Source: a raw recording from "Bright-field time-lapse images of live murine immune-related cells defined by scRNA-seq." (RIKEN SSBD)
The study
The depositors filmed single live mouse cells, then isolated each with an automated cell picker and assigned its type by single-cell RNA sequencing. One set covers three cell lines (T cell, leukemia, hematopoietic progenitor), the other primary blood T and B cells.

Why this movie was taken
It is one recording of many in a collection pairing each cell's bright-field appearance over time with its sequenced type; it was not chosen for an event. It shows one cell typed as hematopoietic progenitor line, from the three-line set, imaged as a mixture (inferred from the file name). Greyscale transmitted light, Nikon Ti2-E inverted microscope, 20x objective, one focal plane, no marker; brightness is optical contrast and depends on focus. 30 frames, 1 min apart, 0 to 29 min. The field is a 32 x 32 µm crop, apparently re-centred on the cell in each frame (inferred), so travel cannot be read. Frames were enlarged 4x from 100 x 100 px (0.08 µm per pixel as shown), with fixed contrast and no averaging. No treatment, stimulus or control is recorded; medium, temperature and substrate are unknown.

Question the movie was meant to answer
None is stated for this movie; what can be seen of the cell's outline, surface and internal texture over 29 min, and do they change?

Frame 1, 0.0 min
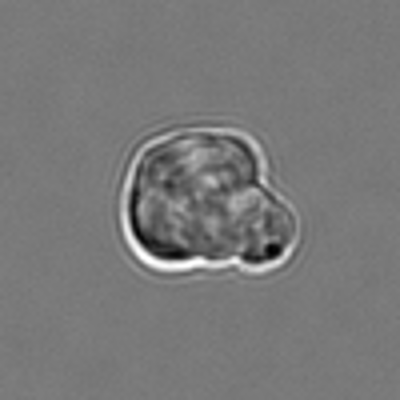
This is a single mouse cell, later typed by its RNA as a haematopoietic progenitor line, a blood-forming cell that grows in suspension. In such cells a large nucleus usually fills much of the volume, and a thin actomyosin cortex under the membrane sets the shape. Uniform cortical tension rounds the cell. Where the cortex weakens or detaches, pressure pushes out a bleb, and where actin polymerises or myosin contracts unevenly, the cell forms a protrusion or polarises. With no stimulus recorded, the movie asks how much of this shape control is at work over half an hour.

The cell is already asymmetric: a broad body about 11 µm across carries a blunt lobe on one side, for a total length near 14 µm. A sharp notch on one flank and shallower indentations on the opposite one mark the junction, but the mottled interior runs into the lobe without a dividing boundary, so I favour one cell with a protrusion over two touching cells. A uropod, a large bleb or a late division remain possible from one frame. The lobe holds a compact dark body near its edge, probably a dense granule, lipid droplet or vacuole. The continuous outline suggests an intact membrane, and no nuclear border can be traced with confidence.

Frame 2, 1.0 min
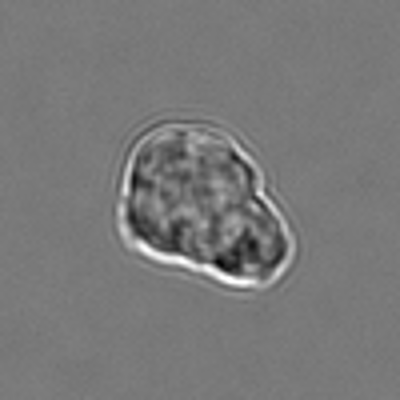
The cell is reshaping its cortex within a minute, so the asymmetry is dynamic. The lobe has changed from a rounded knob to a broader, angular end that continues the line of the body. The notch persists but is shallower, and the opposite flank is straighter. Local actin assembly and myosin contraction, with cytoplasm flowing between body and lobe, could do this in a minute. A roll of a loosely attached cell could contribute, since one focal plane would then show a different profile.

The junction has not narrowed, which gives no support to a closing division furrow, though one interval cannot exclude division. A bleb is usually smooth and clear at first, so the textured contents fit a cytoplasm-filled protrusion or uropod better. The lobe's compact dark body is gone from the edge, replaced by irregular dark patches further in. It may have moved inward or left focus, so its identity stays open.

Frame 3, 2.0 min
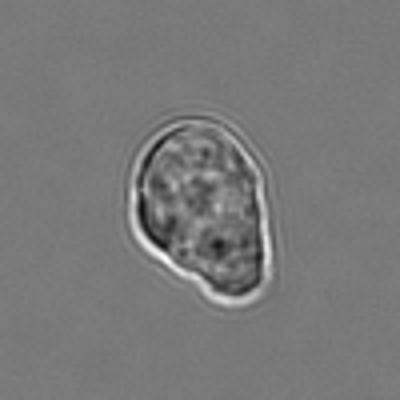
The cell is smoothing its body and lobe into one tapered, pear-like form: the sharp notch has opened into a nearly straight flank, while the opposite flank keeps a shallow concavity just above a rounded, narrower end. Cortical tension on the notched side has probably evened out, or cytoplasm has filled the indentation. A division furrow should deepen from both sides, so its loss on one flank weighs against late division, and the continuous interior makes two touching cells less likely too.

The long axis has also turned by roughly 30°, with overall length still near 14 to 15 µm. The lobe may have swung by contracting on one side and extending on the other, or the whole cell may have pivoted or rolled; without an internal landmark these cannot be separated. A compact dark spot now lies near the base of the lobe. It could be the earlier granule or vacuole back in focus, but its identity cannot be followed.

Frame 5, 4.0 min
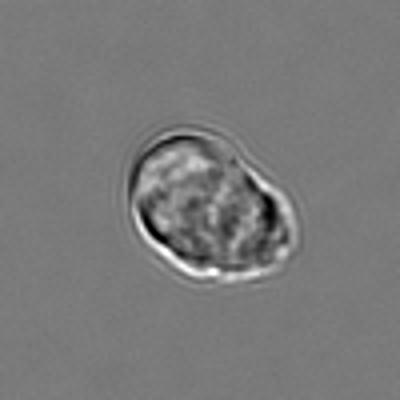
The cell is redirecting its asymmetry, with most of the change in the last minute. It first kept its pear shape while dense bands appeared in the lobe. The lobe then became a broad, blunt end and the long axis turned by about 40°, with little loss of length. A rigid pivot in the focal plane cannot explain this alone: the shallow concavity was on one flank, and after the turn that flank is convex while the opposite one is indented. The actomyosin cortex has probably relaxed on one side and contracted on the other, or the cell has rolled out of plane.

The end opposite the lobe now has a paler cap under a weak rim. This could be cytoplasm pushed forward, a broad bleb or a tilted, defocused surface; one frame cannot decide. The migrating indentation weighs further against a division furrow. The dark spot at the lobe base can no longer be identified.

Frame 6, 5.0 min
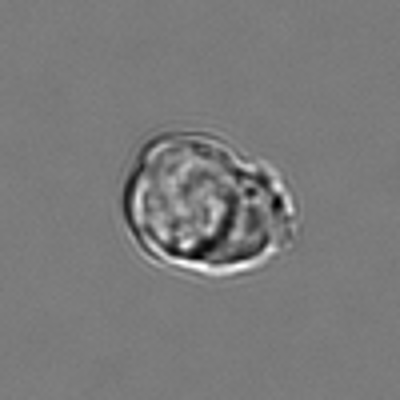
The cell now appears divided internally into a rounded, mottled compartment about 8 to 9 µm across in the broad body and a cytoplasmic lobe. A dark curved band bounds the compartment on the lobe side. My best reading is a large nucleus, its edge now in focus, with most of the organelles crowded into the lobe, as in the uropod of polarised blood cells. Two compact dark bodies in the lobe, probably granules, lipid droplets or vacuoles, fit this. The band also reopens the two-cell possibility I had discounted for lack of a boundary, although the opposite flank runs on without a notch.

The cortex is still active: the flank between body and lobe has indented more sharply, and the lobe tip has become ragged, suggesting small ruffles or blebs. The paler cap has given way to a thin double rim with a small step along the body's end, perhaps a shallow bleb or a tilted edge. Overall length has barely changed, so this looks like internal rearrangement or rolling rather than extension.

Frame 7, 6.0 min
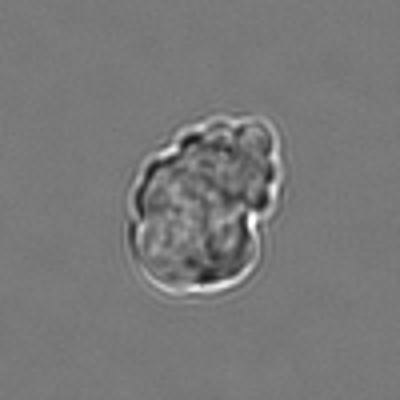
The cell has begun to bleb over one half of its surface. A row of rounded bumps, most about 2.5 to 4 µm across, scallops one end and runs down both adjoining flanks, while the opposite end stays smooth and round. Cytoplasmic pressure is probably pushing the membrane out wherever the cortex has weakened or detached. The bump at the tip has pale contents and a dark line at its base, as a fresh bleb would. Blebs in other cells stop expanding within about 10 to 30 s and retract over 1 to 2 min (PMC4632591), so one-minute frames miss their cycles. Their restriction to one end fits a polarised cortex; early apoptosis is possible, but the cell has not shrunk.

A sharp notch cuts one flank, with only a slight step opposite, so contraction looks lopsided rather than furrow-like. The curved internal band is gone, weakening both the two-cell reading and my confidence in the nuclear border. The axis has swung far enough that rolling or a switch of protruding end are both possible.

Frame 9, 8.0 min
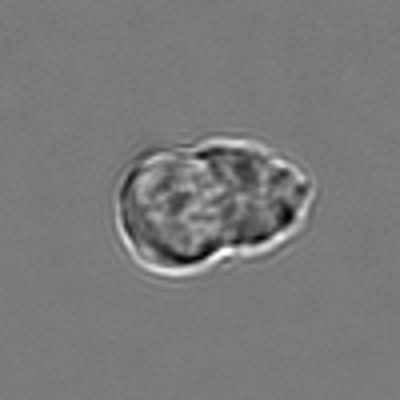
The cell has withdrawn most of its blebs and regained a smooth, tapered outline. By 7 min one scalloped flank was smooth, leaving two bumps on the other; by 8 min the lobe has narrowed to a blunt point. The cortex has probably regrown actin beneath the bulging membrane and myosin has pulled it back. This recovery, without shrinkage or fragmentation, weakens the early-apoptosis reading.

The long axis barely turned at first, then swung by roughly 55° in the last minute. The main indentation stays on the matching flank, so unlike the turn at 4 min, this one could be mostly a pivot of the whole cell with its polarity kept. The opposite flank now has a shallow dip too, making a waist about 8 µm wide beside a 10 µm body. Such a slight waist fits a mild cortical constriction better than a closing division furrow. Dark bodies gather near the lobe tip, as granules or vacuoles in a uropod might, but their identity remains unknown.

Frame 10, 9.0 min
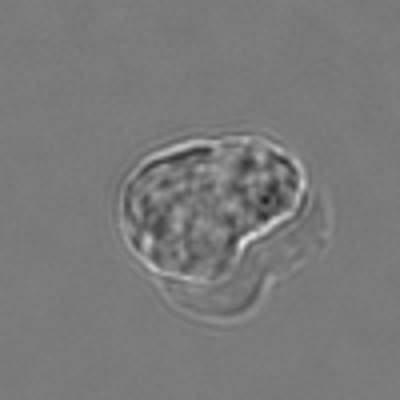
The cell has bent into a bean shape: the indentation between body and lobe has sharpened into a nearly right-angled notch, while the shallow dip opposite has filled out into a smooth curve. One-sided cortical contraction, with the far side relaxing or being pushed out by cytoplasm, would do this. The junction remains about 8 µm wide and is now indented on only one side, which weighs further against a division furrow. The lobe has changed from a blunt point to a rounded end, with several dark bodies of unknown identity still inside it.

Two clear, thin-rimmed bulges beside the notched flank resemble giant blebs, but their rim repeats the cell's own outline, notch included, displaced by about 3.5 µm, and the interior has lost contrast. They are almost certainly a fainter second image of the same cell merged into the frame, not membrane lifted off the cortex, so they give no sign of blebbing or membrane damage. How the second image arose cannot be told from the frame.

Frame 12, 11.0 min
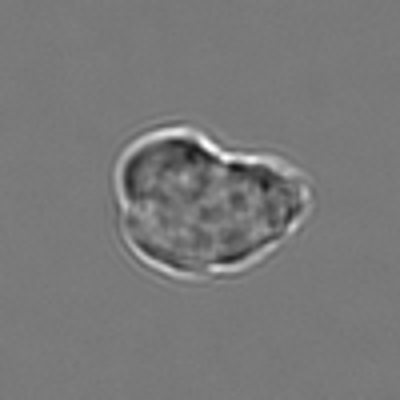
The cell has moved its indentation to the other flank while the lobe stays at the same end. At 9 min only one flank was notched. By 11 min that flank has become a smooth convex curve while the opposite one is indented. At 10 min both flanks look drawn in, but that frame holds two whole overlapping outlines about 3 to 4 µm apart, a merged double image like the one at 9 min, so the order in which the flanks changed cannot be read. Contraction relaxing on one side and strengthening on the other would move the indentation, but a roll about the long axis would look much the same. An indentation that changes sides again argues against a division furrow.

The lobe has narrowed to a blunt, slightly ragged point with dark patches inside, consistent with a contracting uropod or small ruffles. The body remains about 11 to 12 µm wide, and one intact outline remains at 11 min, with no lasting bulge where the clear rims lay.

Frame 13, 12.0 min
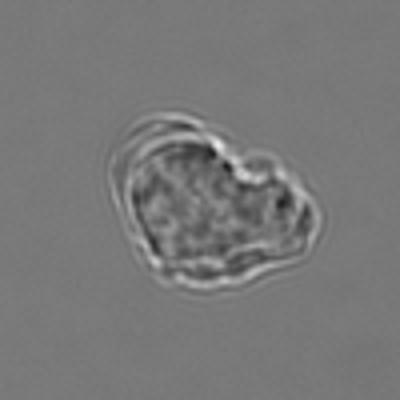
The cell has kept its polarity over this minute: the lobe stays at the same end and the indentation on the same flank, where it appears to have deepened into a cup. Contraction there is probably continuing, while cytoplasm or relaxation may have made the lobe tip blunter. A compact dark body near the tip lies roughly where one lay at 11 min, so it may be the same granule or vacuole.

The clear, thin-rimmed bump in the cup, the pale crescent along the body and the wavy double rim on the opposite flank are not blebs. Shifting the cell's whole outline by about 2.2 µm in one direction reproduces all three: the crescent outside one side, the inner line inside the other, and the bump where the copied shoulder of the lobe crosses the cup. This is another double image, and it also makes the exact depth of the cup and shape of the tip uncertain. Blebbing or membrane damage cannot be inferred here.

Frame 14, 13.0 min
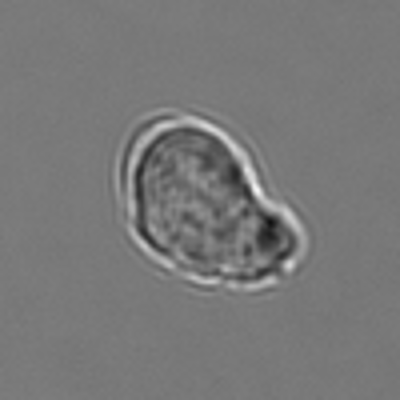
The cell keeps its polarity for another minute. The lobe stays at the same end and the indentation on the same flank, although the cup has opened into a shallow concavity as the long axis swings by about 15 to 20°. Contraction there has probably eased, or cytoplasm has refilled the dip. The opposite flank is broadly convex, with small irregularities only near the lobe, so the cortex is least smooth at that end. The uneven, one-sided junction still gives no sign of a closing furrow.

No clear bump fills the concavity now. A thin second rim still follows the rounded end of the body, about 1.5 µm outside it, in the same direction as the displaced copy a minute ago, so it is probably a weaker double image and not membrane lifting off the cortex.

The lobe now holds a dark, two-part mass about 2 to 3 µm across, near where the smaller dark body lay. Granules or vacuoles may be clustering there, as in a uropod, or the same body may simply have come into sharper focus.

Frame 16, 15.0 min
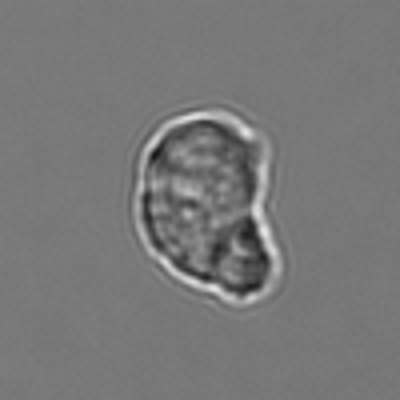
The cell is holding its polarity and bending further at the same junction. By 14 min the concavity on the same flank had sharpened into a notch as the body bulged beside it. By 15 min the notch had opened into a wide angle, while the long axis swung about 25° in all with little change in length. Contraction probably strengthened there and then eased as cytoplasm shifted, though pivoting or rolling could contribute.

The lobe now looks internally separate: a pale line runs inward from the notch, and dark material borders a compartment about 5 µm wide. As at 5 min, this could be a nuclear edge with organelles packed into a uropod, or a cortical fold. The far flank has only a slight step, so a division furrow is still poorly supported. The lobe's two-part dark mass has become scattered patches, through redistribution or a focus change.

A faint, stepped shoulder on the notched side of the body may be a shallow bleb or ruffle.

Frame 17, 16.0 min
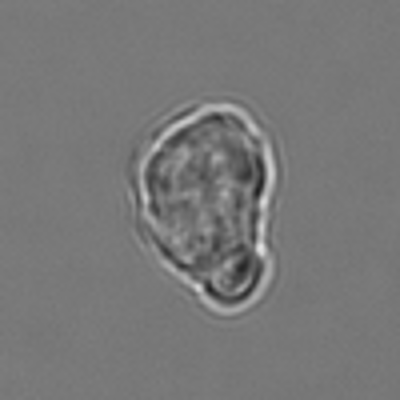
The cell is drawing its lobe into a short, rounded knob at the same end, so polarity persists for another minute. The notch has flattened, and the remaining indentation lies about 3 µm nearer the lobe tip. Cytoplasm has probably filled the old bend while the cortex tightened around the new base, though a roll could expose the same profile. The knob is about 5 to 6 µm wide, with a slight step on each flank.

The knob's smooth outer rim encloses a dark crescent, then a pale inner arc around textured contents. This could be a bleb cap, with membrane lifted from a cortex left behind. However, a faint second contour lies about 1 µm outside the body's opposite flank, and the inner arc lies about as far inside the knob's rim, as one slightly displaced copy of the cell would place them. A faint double image is therefore at least as likely as a bleb cap, and a defocused edge remains possible. The lobe's inner boundary and pale line have changed with the shape, so a fixed nuclear edge there is less likely. The broad base and very unequal parts still give little support to division.

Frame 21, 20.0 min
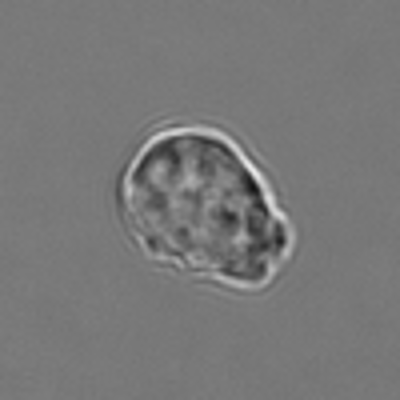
The cell keeps its lobe at the same end but rebuilds it from minute to minute, so its polarity outlasts each shape. By 17 min the small knob had merged into a broader lobe. By 18 min that end was blunt, angular and ragged, and by 19 min it was smooth and round again, with a slight step on each flank. The knob was therefore transient: a retracted bleb or short protrusion fits better than a lasting compartment, though rolling could alter the profile too.

In the last minute the axis swung by roughly 50° and the lobe tip split into two small bumps with a cleft between them, while one flank became ragged. The cortex is probably giving way and contracting locally there; small blebs and ruffles both fit. The opposite end of the body stays smooth.

A compact dark body, prominent in the lobe at 19 min, may be a granule or vacuole, but cannot be followed securely. The junction remains broad, so division is still unsupported, and with no fragmentation or marked shrinkage, so is cell death.

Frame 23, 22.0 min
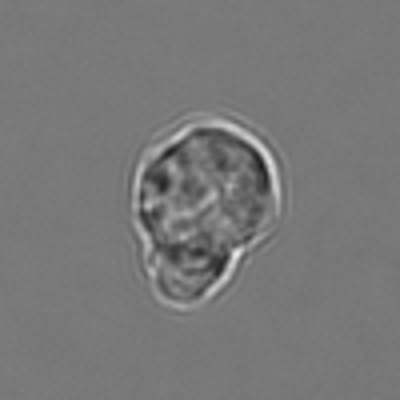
The cell clears the roughness from its lobe, then draws that end out into a more distinct knob. By 21 min the two small bumps have given way to one blunt tip and the ragged flank is smooth, a quick recovery that fits small blebs or ruffles being pulled back by a rebuilt cortex. By 22 min one flank has a sharp notch and the other a slight, wrinkled step, leaving a neck about 7 µm wide beside a body near 12 µm. Stronger cortical contraction at the neck probably pushed cytoplasm into the lobe. The unequal indentation and broad neck still do not establish a division furrow.

The compact dark body at the lobe base at 21 min is replaced by a dark band across the neck, with paler, arc-marked contents beyond. Organelles may be held back while clearer cytoplasm enters, or the lobe may be tilted out of focus.

The axis swings about 55 to 60° in one direction over both minutes, so pivoting or rolling probably accompanies the reshaping.

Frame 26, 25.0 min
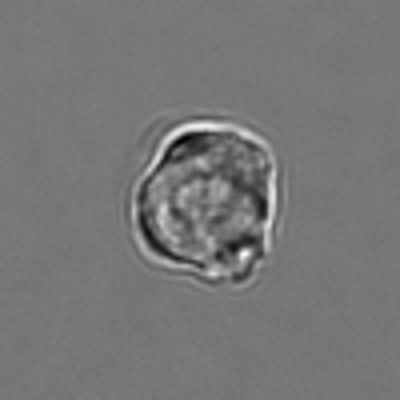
The cell pulls its lobe back into the body, leaving the most compact outline so far and only a ragged remnant at the former lobe site. By 23 min the neck had opened into a broad, angular taper. By 24 min a smaller lobe had formed, now notched on the opposite flank, and by 25 min it was a crumpled nub about 3 µm wide. Overall length falls from about 15 to 13 µm, mostly in the last minute. Cortical contraction probably drove cytoplasm back into the body and folded surplus membrane, though tipping of the lobe out of the focal plane would also shorten the profile. A neck that opens and a notch that changes sides further weaken the division reading.

The nub contains a bright spot beside dark patches, perhaps a vacuole or a small bleb or membrane fold. The body shows a rounded, mottled area about 7 µm across, partly ringed by dark arcs; it could be the nucleus, but its edge is incomplete. The shallow concavity on the far flank shows that the cell has not simply rounded up.

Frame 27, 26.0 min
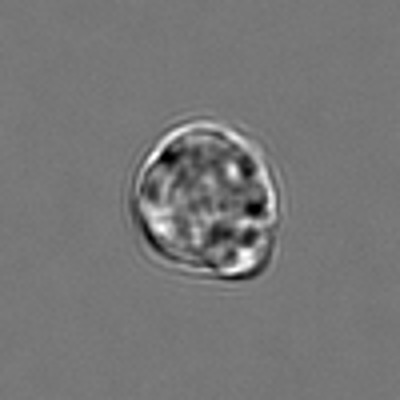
The cell has nearly rounded up, the closest it has come to the shape even cortical tension would give. The concavity on the flank far from the lobe has filled into a smooth convex curve, leaving a body about 11 to 12 µm across, probably because contraction there eased and cytoplasm flowed back.

Polarity is not lost: the crumpled nub at the lobe site has become a smooth, low cap about 4 to 5 µm wide, set off by a small notch on one flank. Cytoplasm may have refilled the folded membrane, or a shallow bleb may have formed, which its pale, smooth margin would fit. Its broad base gives no sign of a furrow.

Several compact dark bodies, about 1 to 2 µm across, now stand out in the lobe and around the body's edge. They are probably granules, droplets or vacuoles, but the rim contrast has also become lopsided, so a focus change or roll could have revealed them. The rounded area I suggested might be the nucleus can no longer be traced, so that reading weakens.

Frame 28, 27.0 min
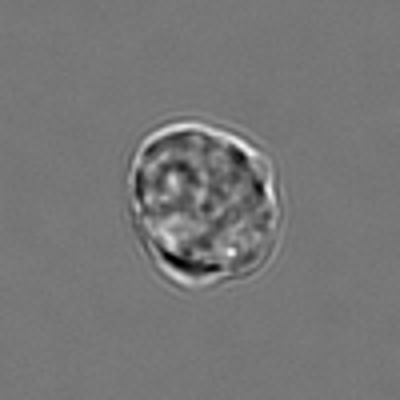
The cell has absorbed most of its lobe into the body, and its cortex now seems to give way at separate places rather than at one pole. The cap's flank notch has smoothed out and mottled contents run through the site without a break, so cytoplasm has probably refilled the neck as contraction eased. This further weakens the division reading.

Two low bulges have appeared. A pale bump about 2 µm wide on one flank, with dark material at its base, looks like a small bleb. Beside the former lobe, a broader cap holds a dark crescent about 5 µm long under a bright rim. It could be membrane lifting off the cortex, but the rim contrast there has reversed, so a tilted or refocused edge is equally plausible.

The compact dark bodies have mostly faded or flattened against the edge, and a dark arc about 3 to 4 µm across now surrounds a pale centre inside. It could be a vacuole or nuclear structure, exposed by rolling or refocusing. The cell remains about 12 to 13 µm across, without visible shrinkage or fragmentation.

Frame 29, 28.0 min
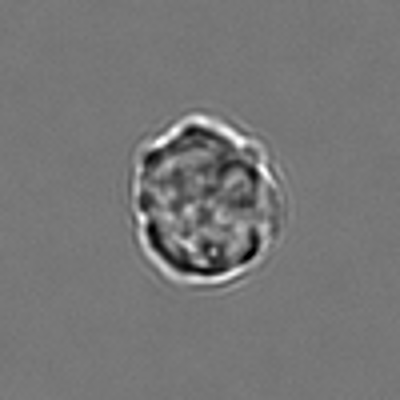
The cell is tightening and faceting its cortex instead of settling into a smooth sphere. The end opposite the dark-crescent cap, gently domed a minute ago, has risen into a blunt peak between two nearly straight or slightly hollow flanks. Local actin assembly pushing out, or contraction on either side, could produce this; a roll could also expose it. This new protrusion lies away from the former lobe, so polarity may be shifting, though one frame cannot establish that.

The small bump on one flank remains about 2 µm wide, so it could be a slow bleb or a ruffle. Beside it, a pale, thin-rimmed margin may be a shallow bleb or a tilted edge.

The cap's notch is gone and its dark crescent now follows most of that end, which favours edge contrast over the local membrane lifting I suggested. A similar dark arc now lies across the cell, but cannot be matched securely to the earlier one. Overall size is little changed, with no fragmentation.

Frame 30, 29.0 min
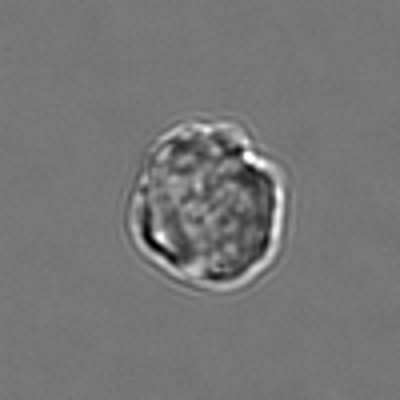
The cell has replaced its single peak with a broad, low cap of two shallow bumps, so the protrusion seen at 28 min was short-lived. Cytoplasm has probably pushed the slack cortex outward there while contraction deepened the sharp notch beside the cap. The bump next to the notch is about 3 µm wide with a pale edge, as a small bleb would have; it may be the earlier flank bump enlarged and shifted, or a new one.

The opposite flank has no matching notch and the cap sits on a broad base, so division remains unsupported. The pale margin has gone from one flank and a double rim appears on the other, while the dark crescent has broken up, which again favours rolling or focus over membrane detachment. The internal arc is no longer distinct.

The cell ends compact, about 12 by 13.5 µm and without fragmentation. Over 29 minutes it repeatedly reshaped its cortex, but the movie does not establish division, death or migration.

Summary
This blood-forming cell's shape reflects a balance between internal pressure and a thin actomyosin cortex. Uneven contraction, actin assembly or cortical weakening probably produced the lobes, notches and bumps seen here, although no marker shows these molecules. At 0 min a body about 11 µm across carried a blunt lobe; the neck smoothed by 2 min, giving a pear shape. At 6 min rounded bumps, probably blebs and mostly 2.5 to 4 µm across, scalloped one half of the cell, and most were gone by 8 min. From about 11 to 22 min one end generally kept a lobe while its form changed each minute: pointed, indented at its base, knob-like, ragged, then knobbed again with a neck about 7 µm wide. Between 22 and 26 min the lobe withdrew, and length fell from about 15.5 to 13.5 µm, nearly all of it between 24 and 25 min. At 28 and 29 min small protrusions appeared elsewhere on the compact cell. Rolling or pivoting probably contributed to many changes. Division, death and migration were not established.

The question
The movie answers the descriptive question partly. The outline clearly changes: lobed at 0 min, scalloped at 6 min, tapered at 13 min, knobbed at 22 min and compact at 29 min. The surface also changes, from mostly smooth to bumpy and back between 5 and 8 min, with smaller irregularities at 20, 25 and 29 min. The interior stays mottled, but its dark bodies, bands and arcs cannot be followed securely, so organelle movement and a nuclear border remain unresolved. Double images at 9, 10 and 12 min, weaker at 13 min and probably faint at 16 and 24 min, obscure the outline; the clear bulges at 9 and 12 min are copies of the cell's edge, not blebs. Background grain is also about a quarter weaker from 10 to 23 min, so a quieter interior in those frames need not be biological. One focal plane cannot separate reshaping from rolling, and re-centring hides travel.

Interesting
1. The probable blebs at 6 min occupied one half of the cell and had largely cleared by 8 min. This could mean a locally weak cortex that was then repaired; in other cells blebs retract over 1 to 2 min (PMC4632591). I am fairly sure of the bumps and moderately sure they are blebs. Imaging membrane and F-actin every second or so, with and without myosin inhibition, would test it.

2. A lobe persisted at one end through several shapes from about 11 to 22 min, then withdrew. This could be a uropod-like polarity that outlasts individual protrusions. Of three other cells of this line in the same collection, one kept a knob on a rounder body for all 30 frames, one extended a knob after about 22 min, and one stayed nearly round, so a lobe is a recurrent but not constant state. My confidence in a uropod is moderate to low, because rolling could mimic persistence. Three-dimensional imaging with myosin, a uropod marker and a nuclear dye would test it.

3. The neck opened, and its notch changed flanks (9 to 11 min, 22 to 24 min). Contraction may shift around the cortex, rather than closing a division furrow. I am fairly confident it is not a completing furrow, but less so about shifting contraction, since the 10 min frame is doubled and hides the first change. Volumetric myosin imaging would test the shift, and DNA and tubulin labels would test division.

